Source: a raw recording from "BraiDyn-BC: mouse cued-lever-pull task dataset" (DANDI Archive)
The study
Wide-field calcium imaging of the dorsal cortex in 25 mice over 15 sessions of learning to pull a lever with the right forelimb within 1 s of a tone and hold it for water.

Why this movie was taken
It is one of many sessions collected to link cortex-wide activity with behaviour; the excerpt was not chosen for its content and may be uneventful. Awake, head-fixed female, VGluT1-Cre::Ai162, 215 days old, training day 14 of 15. GCaMP6s in excitatory neurons, seen through the intact skull, reports population activity, not single cells. Left panel: blue-excited fluorescence. Right panel: blue minus violet dF/F against each pixel's 25th percentile in the clip, -6.2% (black) to +29.9% (white); some vessel signal may remain. Olfactory bulbs top, visual cortex bottom, left hemisphere left. 199 frames, 0-59.4 s, about 0.3 s each (9 raw frames averaged), so faster events are blurred. Scale not recorded. Tones (0.2 s) at 3.9 and 24.0 s, each followed by a successful pull; water at 4.3 and 24.3 s. Longest pulling bouts: 4.2-5.8, 8.5-12.5, 24.3-28.5, 41.6-44.2, 54.8-57.0 s, with shorter ones between. Licks accompany many bouts, longest 4.2-12.5 s.

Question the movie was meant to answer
Does cortical activity change around tones, pulls, licking and water, and if so where and when?

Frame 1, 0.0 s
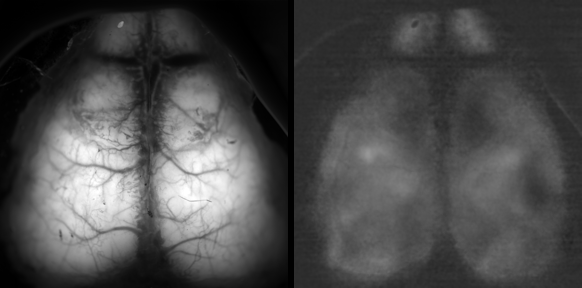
The dorsal cortex of an awake mouse is already moderately active before the first tone, with most areas several per cent above their own quiet-quartile level. Excitatory neurons here carry GCaMP6s, which brightens when spiking and synaptic drive let calcium into cells. Each patch therefore sums many cell bodies and their processes, and it lags the spikes: in transgenic mouse cortex the GCaMP6s signal takes about 0.4-0.65 s to fall by half (PMC4177405). From front to back lie the olfactory bulbs, frontal motor, somatosensory and visual cortex, with retrosplenial cortex along the midline. In other work, motor and somatosensory areas drive and monitor limb and tongue movements. The pulling right forelimb is represented mainly in the left hemisphere, while licking engages both sides. After 14 days of training, the tone should prompt a practised pull, and the recording asks which areas follow cue, movement and water.

Both bulbs are moderately raised, perhaps with sniffing. A small focus in the left hemisphere, probably in somatosensory cortex near the limb maps, stands out, and a weaker band on the right roughly mirrors it. Medial frontal cortex on both sides and a right lateral patch are quieter. The focus could reflect posture, a small movement or spontaneous activity; one frame cannot say. Haemoglobin in vessels darkens the raw view, so some residual blood signal may remain.

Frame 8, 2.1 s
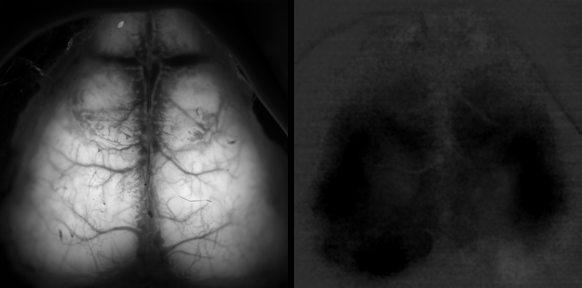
Before any tone, the limb and body somatosensory cortex of both hemispheres swells briefly, and then excitatory activity ebbs across most of the dorsal cortex. The left focus broadens toward the midline and backward within 0.3-0.6 s, probably into hindlimb or trunk cortex. A matching right patch rises with it, while frontal cortex is already dimming. A small whole-body or postural movement could drive this two-sided pattern, though spontaneous activity would also fit. The patches fade over the next second, about as fast as GCaMP6s clears once firing drops, and the bulbs fall too.

By 2.1 s lateral somatosensory cortex and left visual cortex sit below their own quiet-quartile level, and nearly the whole dorsal cortex is quiet together. Right visual cortex brightens alone near 1.8 s, then weakens. Synchronised quiet is the likeliest cause of the trough, but delayed blood-volume changes may deepen it, since vessels now stand out faintly.

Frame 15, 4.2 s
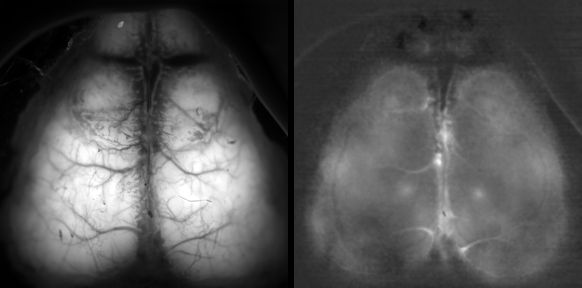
The cortex climbs out of its trough well before the tone, so the cue cannot have started this rise. Retrosplenial cortex on both sides lifts first, from 2.4 s, and frontal motor cortex follows at about 2.7 s. By 3.6 s excitatory activity has spread through medial motor and left somatosensory cortex, while left visual cortex and the bulbs stay low. A spontaneous shift in arousal or preparation for movement could produce this sequence.

Around the tone and the start of pulling and licking, lateral somatosensory areas join on both sides and the formerly quiet lateral frontal patches fill in, probably through combined auditory, motor and sensory drive. No left forelimb bias is evident. Two small mirrored foci, perhaps in posterior parietal cortex, appear from 3.6–3.9 s and persist.

The midline sinus and its feeding veins brighten abruptly at 4.2 s; this is probably vascular signal or brain movement during effort, and it may inflate the broad rise too.

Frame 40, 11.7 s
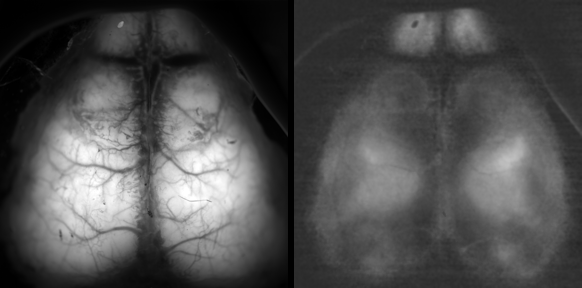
Excitatory drive narrows from the broad rise to the limb and body somatosensory cortex of both hemispheres, while medial frontal and retrosplenial cortex fall back by 5.4 s. The mouse is licking throughout, so this probably reflects touch and limb-position feedback along with motor drive. The small mirrored foci do not last as separate spots.

A hot spot at the front of the left territory, probably forelimb cortex, is already strong at 6.6 s and reaches about 27% by 7.2 s while the mouse licks but does not pull. It peaks near 29% at 8.4-9.0 s, just as the second long pull starts. By 10.2 s its right counterpart dominates, and both then fade. Left forelimb cortex fits right-limb use, but its build-up between the long pulls shows that pulling is not its only drive. Right dominance during continued pulling suggests the left paw is also moving or bearing load. Licking alone would not readily explain this switch.

Visual cortex, especially left, dips around 7.2-7.8 s, then partly recovers. The bulbs climb unevenly from their trough, perhaps through sniffing. The veins have dimmed by 11.7 s, so vascular signal is less likely to explain these patches.

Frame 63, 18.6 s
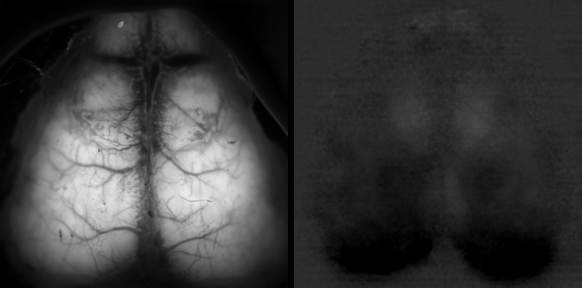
As the long pull and lick bout ends, excitatory drive first spreads, then drains away, with two short self-paced pulls briefly reviving it. At 12.9 s lateral frontal, face or whisker somatosensory and visual cortex are active on both sides while medial frontal and retrosplenial cortex stay low, perhaps reflecting orofacial movement or arousal as the bout closes. By 14.1 s lateral areas have dropped, leaving trunk or hindlimb and visual cortex raised. Right visual cortex stays strongest until 15.6 s, and vascular signal returns along the midline at 15.0 s.

The pull and licks at 15.0-15.5 s revive frontal and limb cortex on both sides, peaking at 15.6 s with the right limb band strongest. A smaller rise at 17.4-17.7 s follows the pull at 17.1-17.3 s, again with a right bias. Brief right-limb pulls therefore recruit both hemispheres, probably with general body and mouth movement. The bulbs outlast the licking, fall by 17.4 s, then partly recover, perhaps with sniffing.

At 18.6 s both visual cortices reach the display floor, with raw fluorescence also down, while medial frontal and retrosplenial cortex are relatively spared. This probably reflects a shift in network state, with synchronised visual quiet; blood signal changes little there.

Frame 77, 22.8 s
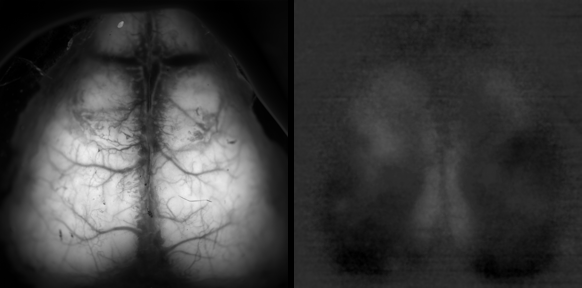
With no tone sounding, excitatory activity moves from a midline network to a lateral sensorimotor one as the mouse makes a short pull. By 19.2 s visual cortex has left its floor, while medial frontal and retrosplenial cortex rise together on both sides around paired quiet patches, probably in trunk or hindlimb cortex. Vessels stand out at 20.1-20.4 s, so some midline signal there may be vascular.

The pull and licks at 20.1-20.6 s come next: lateral frontal, forelimb and face cortex rise on both sides from 20.4 s, and forelimb cortex peaks at 21.0 s, more on the right. By 21.3 s activity has moved back into trunk or parietal and visual cortex, and the bulbs brighten, perhaps with sniffing. This resembles the order at 12.9-15.0 s, so it may be how the cortex unwinds after movement.

Lateral somatosensory cortex then plunges by 22.2 s, about as fast as GCaMP6s clears, so firing there probably stopped nearly together. At 22.8 s retrosplenial cortex and left limb and frontal cortex recover, again before a tone, suggesting a spontaneous change of state or preparation.

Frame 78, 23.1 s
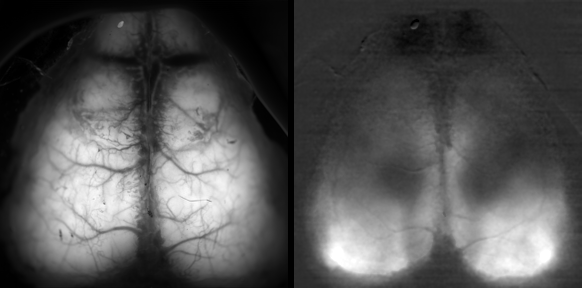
Both visual cortices flip together from the display floor to near its ceiling within one 0.3 s step, almost a second before the tone, so the cue cannot be the cause. Retrosplenial cortex also rises, while paired patches probably in trunk or parietal cortex stay low and the bulbs fall slightly.

A synchronised visual volley, perhaps a rebound from the preceding quiet or a response to an unseen change in light, could produce this: GCaMP6s rises much faster than it decays, and the brightening is two-sided and follows visual territory.

A swing of around 30 percentage points is very large for population activity, but it is present in the blue-excited fluorescence itself, while the violet signal implied by the two panels falls only about 2 points. Blood volume or a mismatch between the two lights therefore cannot account for it. The outlined skull margin and glint come from a very small vertical shift of the whole view, too slight to light up visual cortex alone. Load-sensor movement is also low around this time, and no pull or lick is recorded. An abnormally synchronous burst is possible; such events are known in some GCaMP6 lines (PMC5604087).

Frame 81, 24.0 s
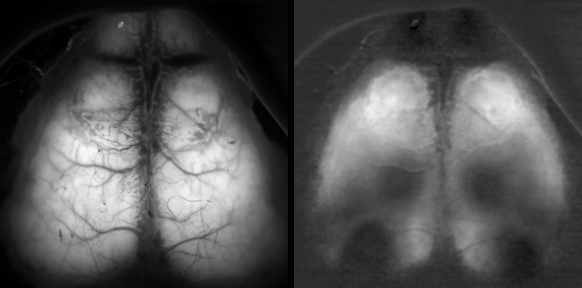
The cortex's excitatory drive moves from the back to the front as the tone arrives. Visual cortex fades in steps over 0.3-0.9 s instead of vanishing at once, leaving quiet patches, probably in primary visual cortex, while its medial border and retrosplenial cortex stay raised. It loses half its signal in about 0.35 s, at the fast end for GCaMP6s in mouse visual cortex (PMC4177405). The violet signal implied by the two panels dips by about 5 points in visual cortex by 24.0 s, as expected if blood flows in after firing. Both favour a real visual volley.

Lateral frontal cortex on both sides first brightens at 23.4 s, before the tone, then partly subsides at 23.7 s. That early rise cannot be cued and may reflect preparation or an uncued movement. At 24.0 s frontal motor cortex surges on both sides and lateral somatosensory cortex joins, while the paired parietal or trunk patches stay low. This frame averages the tone's first 0.3 s, so cue response and pull initiation could both contribute. The surge shows no clear left bias, suggesting general motor or licking drive more than right-forelimb drive alone. Vessel and skull edges sharpen with a slight shift of the view, but the surge itself is in the blue-excited signal and is unlikely to be made by movement.

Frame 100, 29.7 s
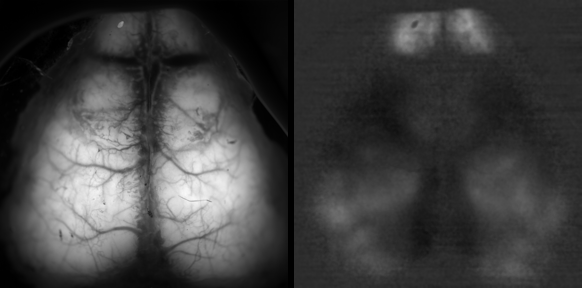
The cued pull starts with a broad frontal and lateral sensorimotor surge, which peaks at 24.3 s as the pull begins and water arrives, then settles into a restricted limb-trunk pattern. By 24.9 s medial motor cortex has fallen, while lateral frontal and forelimb or face cortex stay strong on both sides, more so on the right. This probably combines motor drive with limb and mouth feedback. The midline sinus flares as it did after the first tone, so blood volume or brain movement probably recurs with pull onset; the implied violet signal jumps along the sinus but not in frontal cortex, so the cortical surge is mainly calcium.

By 25.8 s frontal drive has largely collapsed although pulling continues. From 27.0 to 28.8 s excitation holds in paired patches, probably hindlimb or trunk cortex, largely overlapping the territory that was quiet at the tone. Bracing and postural feedback would fit their two-sidedness. They fade by 29.7 s, after the bout ends, as lateral frontal and retrosplenial cortex also sink. The bulbs rise by 25.8 s, dip and brighten again, perhaps with sniffing.

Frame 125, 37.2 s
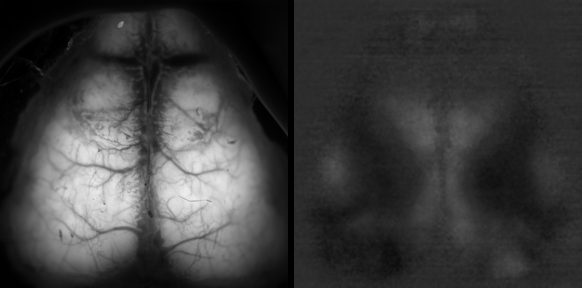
Three short, uncued pulls each recruit the cortex, but in three different patterns. With the pull and licks at 29.8-30.7 s, limb, trunk and probably face or whisker somatosensory cortex rises on both sides, peaking at 30.9 s with the bulbs, while frontal cortex barely joins. This fits limb and mouth feedback with sniffing. Frontal and forelimb territory drops below baseline by 32.1 s.

The pull at 32.7-33.8 s lights right forelimb cortex far more than left, about 19% against 8% at 33.0 s. The lever is worked by the right limb, so its crossed projection does not predict this; the left paw is probably moving or bearing load too. Drive then shrinks to small paired patches by 34.8 s.

Frontal motor and retrosplenial cortex surge together at 35.4-35.7 s on both sides, around quiet limb-trunk cortex, with the brief pull at 35.5-35.7 s. Limb cortex follows only weakly, so a very short pull engages initiation more than holding. The bulbs fade meanwhile, probably as sniffing subsides.

By 37.2 s, with no pull, medial frontal and retrosplenial cortex are raised together around quiet limb-trunk cortex. The sinus stays darker than the flanking cortex, favouring neural activity and suggesting a quieter, internally driven state.

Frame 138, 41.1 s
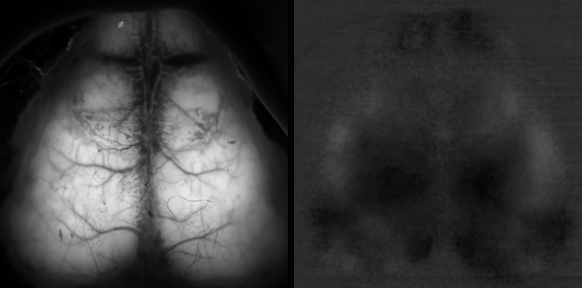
The cortex goes from its midline pattern into an uncued, hemisphere-wide surge with a short pull, then drops into a broad trough. At 37.8 s medial frontal and retrosplenial cortex stay raised while limb-trunk cortex sinks further and left visual cortex joins. By 38.4 s activity has shifted back toward retrosplenial and medial visual cortex.

The mouse pulls and licks at 38.5-38.9 s. From 38.7 s nearly all dorsal cortex brightens, and at 39.0 s it peaks in frontal and lateral sensorimotor territory on both sides. The brightening is seen after the pull begins, so it fits movement execution and feedback, and the same order before the 24.0 s surge shows that such a surge does not require a tone. Raw fluorescence rises about as much as the corrected signal, favouring calcium. Frontal signal then halves in about 0.5 s, as GCaMP6s would if firing stopped.

The bulbs and both visual cortices are the brightest areas by 39.9 s, perhaps with sniffing and arousal, before most areas quieten at 40.5 s. By 41.1 s lateral, probably face or forelimb, cortex rises on both sides, half a second before the next long pull, consistent with preparation or orofacial movement.

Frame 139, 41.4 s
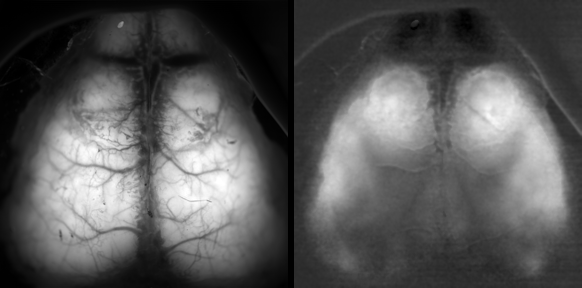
The cortex launches a strong two-sided frontal and lateral sensorimotor surge just as the next long pull begins. With no tone, the cue is not needed. Within 0.3 s, frontal motor cortex goes from near baseline to over 20% above it, and the weak lateral face or forelimb rise becomes a continuous band on each side. GCaMP6s can rise this quickly when many excitatory neurons fire together. The frame spans the pull's start at about 41.6 s, so preparation, motor command and early limb or mouth feedback cannot be separated. The near-symmetry again argues for general movement or arousal drive beyond the right forelimb; ongoing activity is largely bilateral in mouse cortex even without obvious movement (PMC6510533).

Parietal, retrosplenial and visual cortex brighten only modestly. No midline pattern comes first: retrosplenial cortex was below baseline at 41.1 s. Skull and vessel edges appear with a slight shift of the view, but the off-brain background rises by less than one point and the implied violet signal in frontal cortex does not change, so movement or light mismatch explains little of the surge. The frontal sinus stays dark, arguing against blood signal too. The bulbs dim only slightly.

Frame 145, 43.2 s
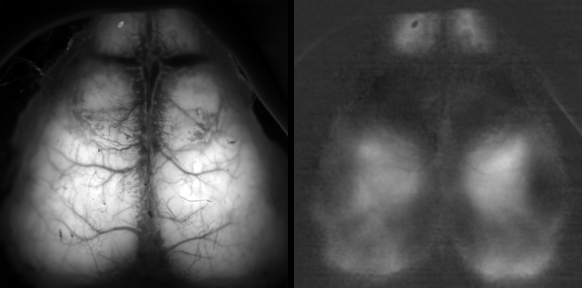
The uncued pull repeats the cortical order of the cued one: frontal motor drive at onset, then sustained limb-trunk activity. Neither the tone nor a fresh water reward is therefore needed for this sequence. Frontal cortex peaks at 41.7 s, more strongly on the right, and sinks to or below baseline by 43.2 s while pulling continues. Its activity thus marks initiation more than holding. The paired limb-trunk patches, already raised during the surge, stand out from 42.3 s and hold as frontal drive drains, probably through postural and limb feedback. The lick sensor falls silent after 42.4 s while the patches persist, so licking is not needed to sustain them. Their right bias again argues against right-forelimb drive alone.

The midline sinus and posterior veins flare at 41.7-42.0 s, just after surge onset, then fade, as at earlier pulls. Frontal signal halves in about half a second, as GCaMP6s clears in mouse cortex. The implied violet signal there dips by 3-4 points at 42.6-43.2 s, after the surge, as blood inflow following firing would. The bulbs recover from 42.3 s, perhaps with sniffing, while posterior visual cortex stays modestly raised.

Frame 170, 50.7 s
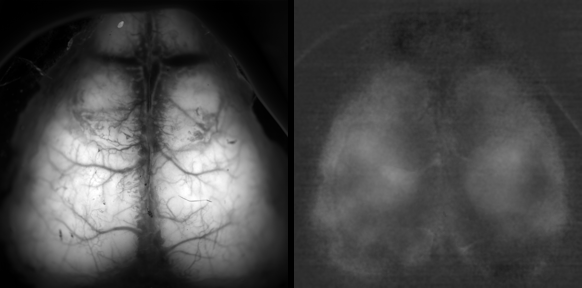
Once the long pull ends, excitatory drive outlasts it briefly, then returns with and without recorded pulls. At 44.4 s the paired limb-trunk patches are still raised but now nearly equal on the two sides, so the right bias has gone. Vessels there stay darker than the tissue, which favours neural signal. The bulbs peak, perhaps with sniffing. By 45.6 s this activity has collapsed, with lateral somatosensory cortex below baseline.

At 45.9-46.2 s frontal and lateral somatosensory cortex, probably face or whisker, rise on both sides, clearly more on the right, with no recorded pull or lick. Whisking, a left-sided face or body movement or spontaneous activity could cause this. Medial frontal, retrosplenial and visual cortex lift at 46.8 s around quiet limb-trunk cortex.

The short pull and licks at 47.2-47.8 s revive nearly all areas; limb-trunk cortex peaks at 47.7-48.0 s and the bulbs at 48.3 s. Nearly everything then drops, visual cortex staying deepest at 49.5 s with little blood-signal change, so this is probably synchronised quiet. Another pull with licks at 50.2-50.6 s brings lateral frontal, face and limb-trunk cortex back on both sides by 50.7 s while the bulbs stay low, so bulb activity is not tied to this network. Midline veins brighten, so vascular signal may contribute.

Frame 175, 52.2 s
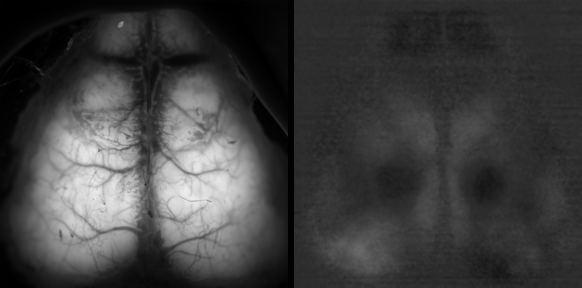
The cortex unwinds from a short pull in a front-to-back sequence, then resets into its midline pattern. After the pull at 50.2-50.6 s, frontal cortex dims first, at 51.0 s, while lateral somatosensory and visual cortex stay raised on both sides and the bulbs brighten, perhaps with a sniff. Limb and face cortex then sink, until at 51.9 s frontal and lateral sensorimotor cortex lie far below baseline and only visual cortex remains active, more on the left. A similar order followed the pull and lick bouts ending at 12.5 and 20.6 s, so it probably reflects how areas fall silent after movement, although an internal sequence is not excluded. Visual cortex was the deepest part of the 49.5 s trough but is spared here, so these quiet states are not all alike. The fall is about as fast as GCaMP6s clears, with little blood-signal change, so firing probably stopped abruptly.

By 52.2 s medial frontal and retrosplenial cortex rebound while the paired limb-trunk patches stay quiet, so those patches lag the recovery. The sinus stays darker than the flanking cortex, favouring neural signal. Left visual activity persists as the bulbs fall.

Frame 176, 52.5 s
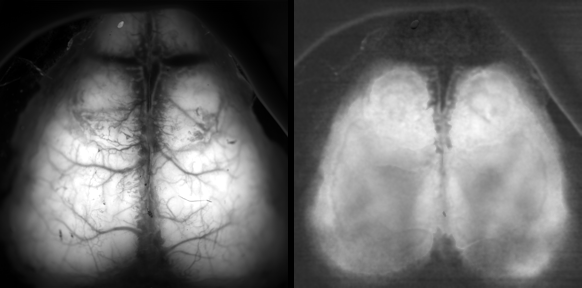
The cortex erupts from its midline pattern into a near-global excitatory surge as the mouse makes a short uncued pull, with licks, from 52.6 s. Within 0.3 s, frontal motor cortex on both sides goes from slightly raised to over 20% above baseline, and lateral somatosensory and retrosplenial cortex rise strongly too. The frame spans the pull's start, so preparation, command and feedback merge. The limb-trunk patches brighten but lag the areas around them, and visual drive shifts from a left focus to a right posterolateral one. The same order, midline pattern then surge, appeared before 24.0 and 39.0 s, but not before 41.4 s, so the midline state may often, though not always, precede these surges. The pull lasts only 0.3 s, so surge size does not simply follow pull length; an arousal burst or abnormally synchronous firing could add to it.

The raw fluorescence brightens as much as the corrected signal, and the bulbs stay low, so this is not a uniform light change. The frontal sinus stays dark and the implied violet signal in frontal cortex barely moves, arguing against blood signal. Skull and vessel edges brighten, but the view shifts very little and the off-brain rise is under one point, so movement explains little of the surge.

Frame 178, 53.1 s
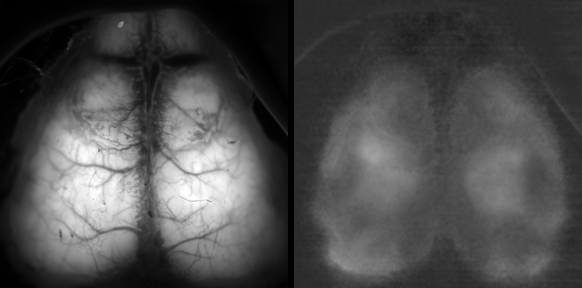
The surge collapses within 0.6 s, and the cortex is left with the restricted limb-trunk pattern that followed frontal drive at both long pulls shown in detail. Frontal motor and retrosplenial cortex fall from about 20% to 4-7% above baseline by 53.1 s. The paired limb-trunk patches, which lagged at the peak, lose least and now stand out. A hot spot at the front of the left patch, probably forelimb cortex, is the strongest site, which would fit right-forelimb feedback from the pull that ended at 52.9 s. Repeating this order with a 0.3 s pull shows that the lever need not be held for long to bring out limb-trunk activity, and makes movement likelier than a purely internal arousal burst.

Frontal cortex halves in about 0.5 s, consistent with GCaMP6s clearing after a single brief volley. The implied violet signal there dips by about 2 points at 53.1 s, as delayed blood inflow after real firing would. Posterior veins near the midline brighten at 52.5-52.8 s, as at earlier pull onsets. Visual cortex stays modestly raised at its posterior margin, more on the left, while the bulbs remain low.

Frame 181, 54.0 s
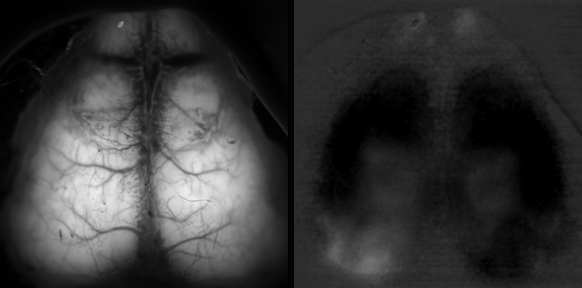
Excitatory drive drains out of the areas that led the surge, and the cortex is back in a deep frontal and lateral quiet before the next long pull. The limb-trunk patches outlast the rest: they are sharply isolated at 53.4 s, with the left forelimb hot spot joined by a focus further back, probably trunk or parietal cortex, then fade on both sides by 54.0 s. This fits brief limb and postural feedback ending.

Frontal motor and lateral somatosensory cortex slip below baseline at 53.7 s and reach the display floor at 54.0 s. The deepest loss covers surge territory 1.5 s later. Blood inflow after the surge may add a little, but the implied violet dip, about 2 points at 53.1-53.4 s, has mostly passed by 54.0 s, so a rebound drop in firing is the likelier cause. The off-brain background stays steady, so a global light change is unlikely.

Left visual cortex stays active while the right falls, closely repeating 51.9 s and strengthening the case for a recurring state. The bulbs rebound from 53.4 s, perhaps with sniffing.

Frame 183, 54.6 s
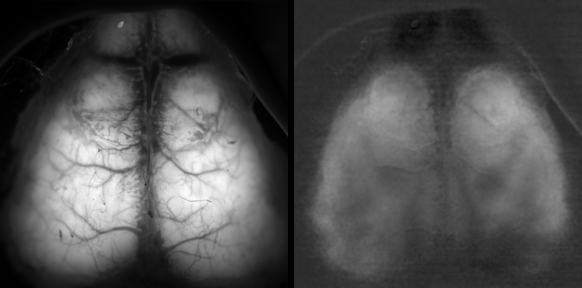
The cortex leaps out of deep quiet into a two-sided frontal and lateral sensorimotor surge as the last long pull begins, with no tone. At 54.3 s frontal and lateral areas are still at the display floor, while limb-trunk and left visual activity fade. One 0.3 s step later, frontal motor cortex is the most active region, slightly more on the right, and a lateral face or forelimb band joins on both sides. The frame probably spans pull onset near 54.8 s, so preparation, command and early feedback merge. The limb-trunk patches again lag.

No midline pattern comes first, unlike before 24.0, 39.0 and 52.5 s, so that state is not required for a surge.

Raw cortical fluorescence rises and the sinus stays dark, favouring excitatory firing over blood signal. The swing is close to or above 20 percentage points in places, but the implied violet signal changes by less than half a point in frontal cortex and the view shifts only slightly, so movement or light mismatch adds little. The bulbs dim by a few points.

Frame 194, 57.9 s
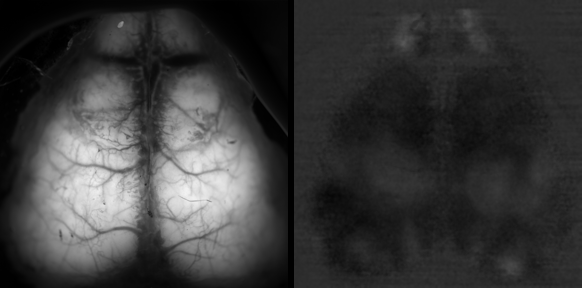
The last long pull runs through the same cortical order as the earlier ones: frontal drive at onset, limb-trunk activity while the lever is held, then quiet. Frontal and lateral sensorimotor cortex peak at 54.9 s, near the display ceiling on both sides and slightly stronger on the right, just after the pull begins. At 55.2 s frontal cortex has halved as the limb-trunk patches stand out. By 55.8 s frontal cortex is below baseline although pulling continues, again linking it to initiation more than holding, though blood inflow may deepen the dip. The patches sharpen and regrow to a second peak at 56.4-56.7 s, now nearly equal on the two sides. The lick sensor shows only one contact, near 54.9 s, so this hold activity does not need licking. Vessels crossing the patches stay darker than the tissue, favouring excitatory firing, probably from posture and limb feedback, over blood signal.

The bulbs and posterior visual cortex rise with this hold phase, perhaps with sniffing and arousal. The patches and bulbs outlast the pull's end at 57.0 s, then mostly vanish between 57.3 and 57.9 s. Raw fluorescence dims too, and limb-trunk signal halves in about 0.6 s, so firing probably stopped. Only a small right visual focus and faint bulb activity remain.

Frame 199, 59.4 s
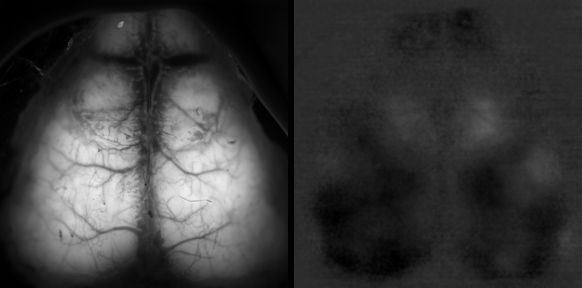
With the last long pull over and no recorded pull or lick, the cortex stays mostly quiet, while weak activity returns in frontal cortex and in one lateral patch. From 58.2 s a right lateral area, probably face or whisker somatosensory cortex, rises largely alone and broadens by 58.5 s. This would fit left-sided facial touch or whisking, but spontaneous activity is also possible. Medial frontal motor cortex rises on both sides, more on the right; both areas sag by 59.1 s and recover at 59.4 s, still far weaker than a pull-onset surge.

The limb-trunk patches, the most active areas during the hold, become the quiet gaps behind the frontal foci. This resembles the earlier midline pattern, but retrosplenial cortex only hovers slightly below baseline, so the match is partial. Firing there has probably fallen after postural feedback ends, but the implied violet signal is rising as blood drains back, and subtracting it may exaggerate the dip.

The bulbs brighten slightly at 58.5 s, then drop below baseline, perhaps as sniffing stops. Visual cortex sinks too, and its small right focus fades last.

